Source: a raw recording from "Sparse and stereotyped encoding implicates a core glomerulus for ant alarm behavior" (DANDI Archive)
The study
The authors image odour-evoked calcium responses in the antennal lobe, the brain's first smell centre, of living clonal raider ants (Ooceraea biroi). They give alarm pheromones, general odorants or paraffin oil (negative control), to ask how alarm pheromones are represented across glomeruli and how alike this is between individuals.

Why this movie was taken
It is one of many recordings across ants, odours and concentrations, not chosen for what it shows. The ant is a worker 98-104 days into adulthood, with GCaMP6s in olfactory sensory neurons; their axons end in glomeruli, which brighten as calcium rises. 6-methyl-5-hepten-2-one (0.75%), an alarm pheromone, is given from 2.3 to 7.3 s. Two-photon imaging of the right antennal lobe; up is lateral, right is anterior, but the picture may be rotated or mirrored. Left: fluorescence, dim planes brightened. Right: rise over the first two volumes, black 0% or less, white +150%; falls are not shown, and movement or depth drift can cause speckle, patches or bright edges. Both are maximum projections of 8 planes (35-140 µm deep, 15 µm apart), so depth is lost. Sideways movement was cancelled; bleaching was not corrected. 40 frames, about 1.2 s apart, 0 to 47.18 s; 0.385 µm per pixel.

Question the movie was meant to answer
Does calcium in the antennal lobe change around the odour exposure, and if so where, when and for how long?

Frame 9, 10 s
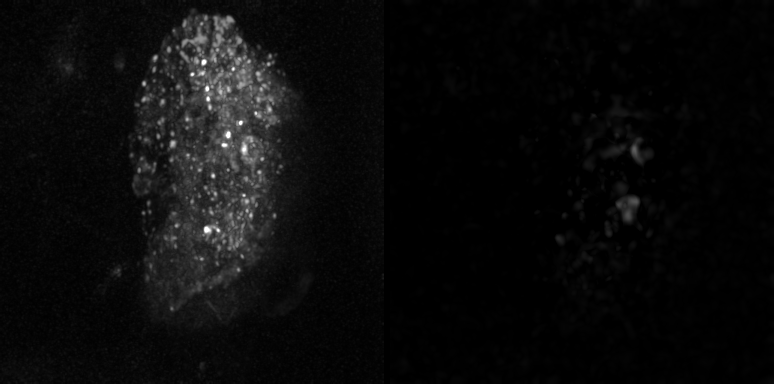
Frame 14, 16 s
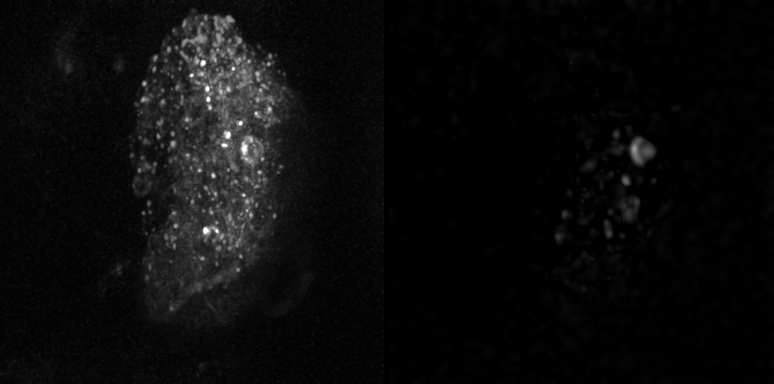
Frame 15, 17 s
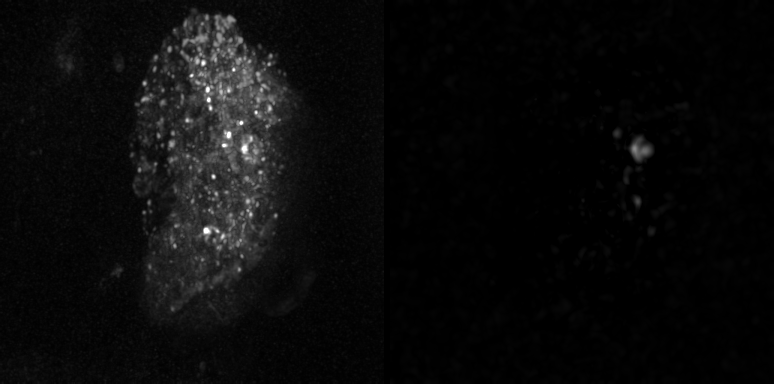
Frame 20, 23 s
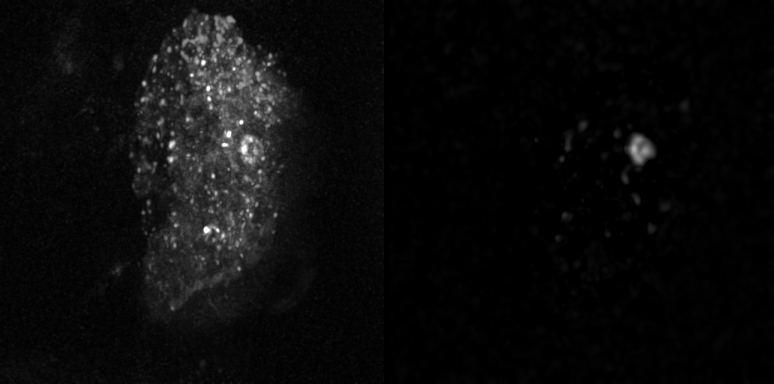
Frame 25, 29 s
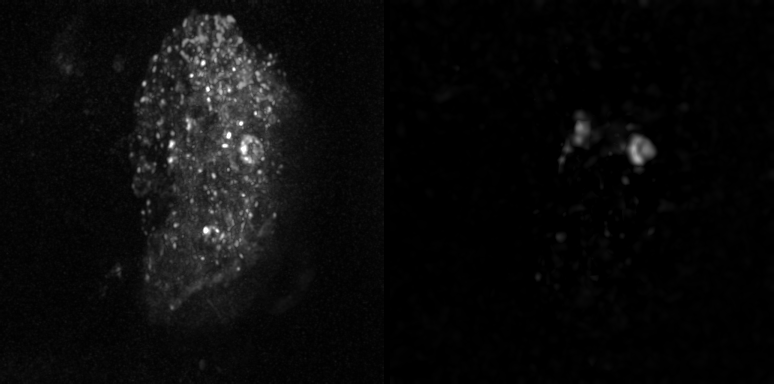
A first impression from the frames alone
Input to one glomerulus starts slowly during the odour and is still rising or raised 40 s after it ends. Seen: a posterior rim signal begins at about 5 s, during delivery. It becomes a crescent at 8-10 s and a full patch by 16 s, then strengthens to 23 s and again to 40 s without returning to baseline. Neighbouring bright puncta hold steady, and the signal survives the 17 s and 24-25 s dips in specks. Established: GCaMP6s decay takes at most a few seconds, so the indicator alone cannot hold this signal. The notes report the same course in two other ketone recordings from this ant. Inference: the sensory neurons are firing tonically. Possible causes are slow perireceptor clearance or partitioning of the ketone, a receptor current that switches off slowly, or a switch to a persistently active terminal state. Similar size at 0.75% and 12% suggests an almost all-or-none or non-odour trigger such as airflow or laser warming.

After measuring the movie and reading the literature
Ant smell signal outlasts odour by 40 seconds
In three recordings of one clonal raider ant, the sensory input to one small spot of the brain's smell centre brightens slowly around a 5-second puff of the pheromone 6-methyl-5-hepten-2-one and stays bright until recording stops, about 40 seconds after the puff; whether the odour causes this was not tested against a no-odour control.

What the finding most needs is missing: no trial without odour was available for any ant. Persistence can be judged here; its cause cannot.

In this ant one glomerulus brightens slowly around a five-second puff of 6-methyl-5-hepten-2-one. It is dim during the puff, reaches half its height near 16 s and is still bright at 47 s. The disc rises 70-90% while its surroundings fade by a tenth. Its late change is 0.66; no other place in the lobe exceeds 0.20, and sideways shift stays within 0.3 px. The reader overstated the climb: most of the glomerulus plateaus from 25-30 s, and one anterior spot steps up around 40 s.

All three recordings of this ant show it at one place, with half-rise at 13-17 s. Across the five ketone movies, two ants in all likelihood, the spot exceeds everywhere else in three; one is borderline and one fails because the tissue moves. In the second ant's better movie it remains 56% up when the tissue returns to its starting pose, although another site rises more. A different ant given 4-methyl-3-heptanol shows no comparable glomerulus in pose-matched frames, but ant and odour differ together.

Could the display have made it? The dF/F panel hides falls, takes the largest of eight planes and rests on two baseline frames, so it makes speckle. It is not the sole source, since the left panel shows the rise. That panel is also a maximum projection, with clipping; planes are 15 µm apart, so slow axial drift bringing a glomerulus into a plane is not fully excluded. In the main movie such drift should alter other places too, and it does not.

Several measurements pull the other way. A second glomerulus brightens alone from about 27 s, so unprompted or delayed events happen. The target was creeping up between the two baseline frames in some movies. The contrast with a fast neighbour that fades is clear in the dF/F panel but not in the left panel. One movie of the second ant jumps at about 19 s instead of ramping.

I favour a real, probably odour-driven response held on by slow termination at or near one receptor. Lingering odour is the main rival. Spiking is inferred. In flies, a half-second pulse can leave one receptor neuron firing for minutes (PMC4735300), so this is a new case of a known kind at most. The source paper could not be opened; judging from its companion's methods, it probably already plots this trace. Oil and no-stimulus trials in the same ant, for minutes, would decide odour dependence.

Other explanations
1. Lingering odour in tubing or sensillum lymph, about 20%. For: lipophilic ketone, two doses alike. Against: the first responder fades in the dF/F panel in the same trial (not clearly in the left panel), and a highly sensitive receptor reading a faint tail should respond early. The dose comparison rests on one 12% trial.
2. Movement or axial drift: about 5% for the main movie, much more likely for 997974 and 993816. Against in the main movie: 0.3 px shifts and 0.66 against 0.20 elsewhere. Not excluded: a 10 µm glomerulus can lie between planes 15 µm apart, and correlation falls slowly.
3. Spontaneous event or brain state, about 10%. For: the late solitary glomerulus, and no trial without odour. Against: 3 of 3 recordings of the main ant, with half-rise 13-17 s. Timing is less alike in the second ant (12.1 and 18.1 s).
4. Laser or scan onset, or airflow, about 10%. For: no oil control; frame 1 to 2 rise at the 97th, 98th, 62nd, 81st and 93rd percentiles. Against: the 12% left-panel ratio is flat (0.01-0.04) in frames 3-6, then climbs from frame 7, although its dF/F panel steps to about 40 at frame 3 and stays there. Heptanol, pose-matched frames 19 and 31-32, has no comparable glomerulus: 0.34 at the lobe edge, 0.27 or less elsewhere. Unmatched frames 35-40 reach 0.53, and that is another ant.
5. Circuit modulation of terminals or slow calcium extrusion without spikes, about 15%; untested.
6. All-or-none switch: not supported; the rise is graded and the 12% response declines.

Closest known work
Nearest opened: PMC4735300 (Boyle et al. 2016; passages read). A 0.5 s pulse of methyl 2-propenoate leaves the fly Or42b neuron firing about 60 spikes/s above spontaneous for minutes; methyl propionate does so for nearly 220 s, while two other neurons it drives end normally. Same: brief odour, one channel held on. Differs: spikes with an immediate phasic peak there; axon calcium with a slow ramp here. What is left as new: the animal, the ligand and the ramp, unless the unread source paper reports them.
PMC5960692 (passages read): a median 27% of fly sensory-axon glomerular responses are prolonged, though most positive ones reach baseline within 20 s.
PMC11265976 (passages read): same transgenic line and method; 3-hexanone responses in PGb decline more slowly in old ants.
PMC13733831 (abstract only): spontaneous activity in developing ant sensory neurons, not adult.
PMC9941220 (passages read): alarm behaviour; no match for this ketone.
Montague et al. 2011 (PMC3116233, not open): 'supersustained' responses, known only from its title in Boyle's references.

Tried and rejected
Rejected: sideways movement as the cause in the main movie; an odour-off response, because onsets cannot be fixed (2.5-5.5 s); an all-or-none state. Withdrawn after rechecking: 'same place and timing in five of five ketone movies', because only 3 of 5 exceed the rest of the lobe and 993816 jumps at about 19 s; the fading of the first responder as a firm fact, because only the dF/F panel shows it clearly; a dose claim, because there is one 12% trial. Counting 993816 and 993882 as two ants was dropped: their baseline pictures correlate 0.56, against 0.02-0.06 between different ants and 0.52-0.75 within the main ant.

